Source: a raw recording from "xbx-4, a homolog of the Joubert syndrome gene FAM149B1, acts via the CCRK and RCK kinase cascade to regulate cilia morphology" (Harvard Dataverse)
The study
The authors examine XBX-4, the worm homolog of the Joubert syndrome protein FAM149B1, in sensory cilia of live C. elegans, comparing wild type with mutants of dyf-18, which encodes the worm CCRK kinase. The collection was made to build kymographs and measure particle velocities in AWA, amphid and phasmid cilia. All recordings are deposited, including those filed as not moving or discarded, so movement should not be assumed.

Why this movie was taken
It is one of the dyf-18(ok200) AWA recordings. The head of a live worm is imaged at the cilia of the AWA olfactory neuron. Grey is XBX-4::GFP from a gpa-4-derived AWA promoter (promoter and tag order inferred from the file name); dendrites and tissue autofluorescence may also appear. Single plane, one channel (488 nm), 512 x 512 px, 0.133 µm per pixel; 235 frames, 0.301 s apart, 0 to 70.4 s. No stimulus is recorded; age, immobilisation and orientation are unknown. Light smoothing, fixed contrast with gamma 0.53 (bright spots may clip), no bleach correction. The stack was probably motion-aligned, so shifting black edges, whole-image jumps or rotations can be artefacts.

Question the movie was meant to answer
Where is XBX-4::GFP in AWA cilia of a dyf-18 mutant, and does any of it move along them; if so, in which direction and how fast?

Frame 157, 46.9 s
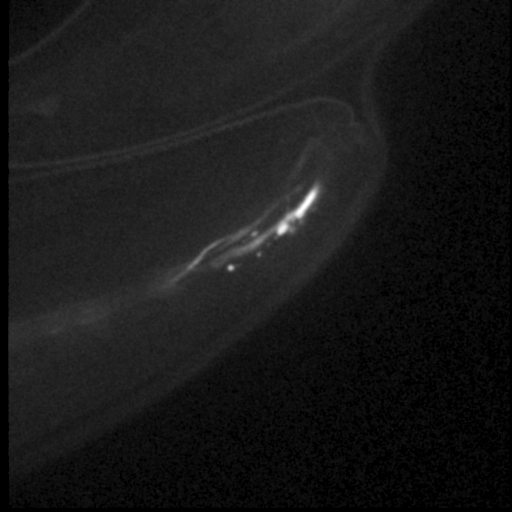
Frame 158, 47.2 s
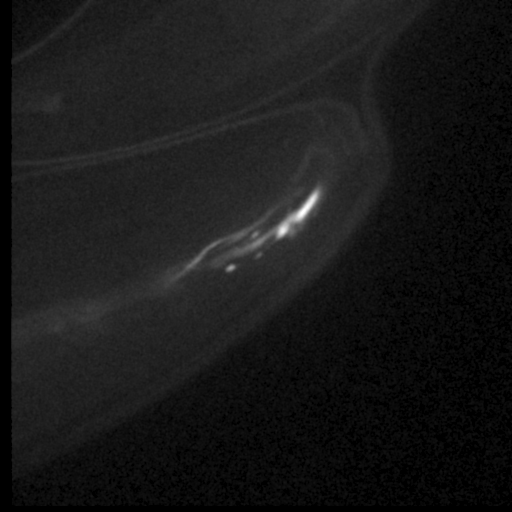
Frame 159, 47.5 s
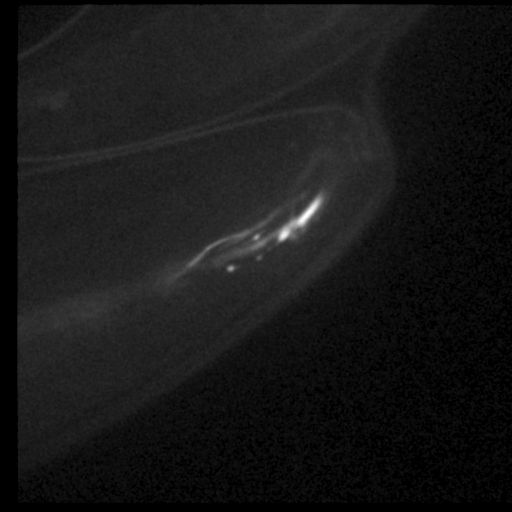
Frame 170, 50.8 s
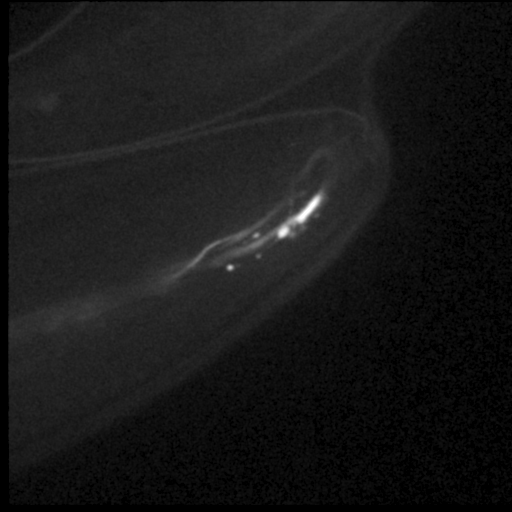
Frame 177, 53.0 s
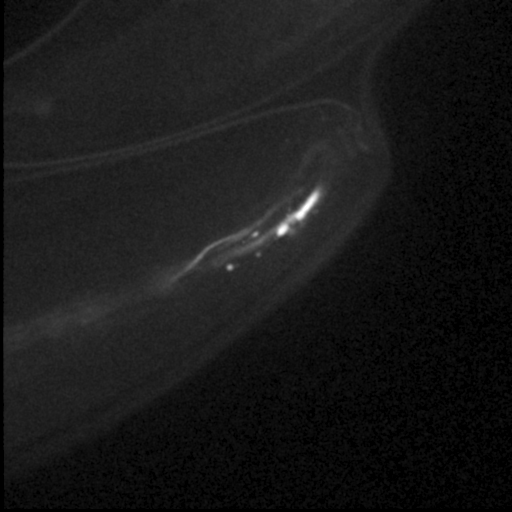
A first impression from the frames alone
XBX-4 drops sharply between the thick rod and a thin looping extension that may be the rest of an overlong cilium. Frames: a faint arch leaves the rod tip, runs several µm forward and bends back. It is clearest near 50 s and weakly present at many other times, such as 0, 26.5 and 44.8 s, so it is not new growth. Even at its clearest it stays much dimmer than the roughly 5 µm rod. Established: loss of DYF-18/CCRK lengthens worm cilia. Inference: if the arch is ciliary, XBX-4 is not spread along the elongated cilium. It would be held in a proximal zone, with only traces in the overgrown part folded back inside the head. That would suggest a proximal-segment or doublet-region preference, or failed delivery to the extension. Depth, a thinner shaft, or a lip or glial fold could also give the contrast.

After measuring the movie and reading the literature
Dim loop beyond a bright worm cilium
A faint hairpin lies ahead of a bright cilium in one mutant worm; it is real and its visibility changes with focus, but because one of two normal worms shows a similar bright-to-dim step and one of three other mutants has a long cilium that stays bright, its dimness is not evidence that the mutant holds the protein back from overgrown cilium.

The first reader proposed that XBX-4 is held in a thick rod and kept out of an overgrown, looped extension of a dyf-18 cilium. The tests that would decide this, a membrane or axoneme marker, a z-stack and a non-transgenic worm, cannot be run here.

The hairpin is real. It exceeds the maximum of a displaced control in 202 of 235 frames and is sharpest at frames 166-168. It was there from frame 1, so it did not grow. At its best it is at least 18-20 times dimmer than the clipped rod.

Focus explains part of its behaviour. The limb is narrowest, 0.82 um, when brightest, and wider at other times; its amplitude doubles in the event while its integral rises about 1.5 fold. Rod-tip edge sharpness follows it, but lip sharpness runs the other way, which fits only if the lips lie at another depth. Focus therefore accounts for the flicker, not for the full drop. I withdraw a stronger claim that the loop is mainly out of focus.

Comparison weakens the proposed cause. In the main movie the arch is brighter at its apex than beside the rod, odd for a protein confined proximally. One of three sister mutants, 033, has a 17.7 um hairpin plainly carrying XBX-4, yet still 8-10 fold below its rod; that drop favours the reader. Another, 011, has a 15.8 um bent cilium bright nearly to its tip; that opposes it. The third, 035, shows no loop. One of two wild-type worms, 076, shows an 18-fold step from bright segment to bent extension. A bright-to-dim step is thus neither constant in these mutants nor unique to them.

My reading, at about 60%, is a thin, partly defocused AWA ciliary extension beside a thicker or bundled rod. The ciliary and AWA identity, shaft thickness and the cause of the drop are inferred. A real decline of XBX-4 along the cilium remains at about 20%, and a lip or glial fold at about 15%. Whether the arch joins the rod or the second process is unresolved.

Processing matters: one optical plane, clipping, gamma, smoothing and motion alignment all affect the ratio, and averaging penalises thin structures. They could alter its size; they are unlikely to create an arch that keeps its shape across single frames.

The source paper could not be opened, and the record is silent. The nearest paper opened, PMC9391949, already reports that dyf-18 loss elongates cilia and says AWA lacks clearly demarcated segments. What is left is an uncalibrated brightness ratio on one looped extension, of low interest.

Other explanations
1. A true decline of XBX-4 along the cilium, graded or proximal (about 20%). For: at least 18-20x drop at best focus, 8-10x in 033 (2 of 4 dyf-18 movies). Against: 011 bright to near its tip (1 of 4), a similar step in 1 of 2 wild types, and a main arch that brightens away from the rod. Even if true it would not be shown to be caused by dyf-18 loss or overgrowth.
2. Lip, glial or cuticle fold or autofluorescence (about 15%). For: comparable dimness to lip and cuticle lines, weak joins. Against: shape and place match the labelled 033 loop. No non-transgenic control.
3. Local XBX-4 change or transport at 50 s, or alignment or display artefact alone (about 5%). Against: present from frame 1, shape kept over many frames. For: integral rises about 1.5x, alignment jumps at frames 158-164.
Within the best explanation, origin from the rod or from the second upper process is unresolved.

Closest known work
Nearest opened: PMC9391949, same laboratory and pathway, membrane-marked AWA. Same: dyf-18 or dyf-5 loss elongates cilia and the pathway shapes AWA cilia; it states that AWA cilia lack clearly demarcated middle and distal segments, which weakens a segment reading. Differs: no XBX-4 distribution; figure not seen. It cites Maurya 2019, not opened. Left as new: only an uncalibrated XBX-4 brightness ratio on one looped extension.
PMC8185565 (passages opened): CEPH-41/CEP41 is excluded from the distal segment of amphid and phasmid cilia; different protein, no dyf-18 mutant.
PMC13126320 (passages opened): summarises xbx-4 effects on AWA shape; no XBX-4 distribution in the passages read.
PMC11593760 (passages opened): AWA cilia are arborised, ends embedded in glia; no XBX-4 in the passages read.
PMC8692433 (source): tried, unavailable.

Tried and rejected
My first title, that the loop is mostly out of focus, is withdrawn: the width test supports focus for the variation but not for the whole drop. A fixed-trace limb series went negative when the head shifted and was replaced by a position-tolerant search with a displaced control. That search takes the best position, so it is biased up; the control carries the same bias. Lip sharpness as a shared-focus indicator came out opposite. Brightness was not compared between movies, only ratios within each. Averaging over frames 1-30 and the medians used for sister movies blur thin structures more than thick ones and can inflate ratios; 033 looks stable in sampled frames. Stability control: the 033 loop varies 0.097-0.170, mostly a slow decline, whereas the main arch ranges from about 0 to 0.042; but wild-type 076 extensions also vary 2.7-3.7 fold. Gamma inversion assumes zero offset. New growth rejected. Six searches found no XBX-4 profile along AWA loops.

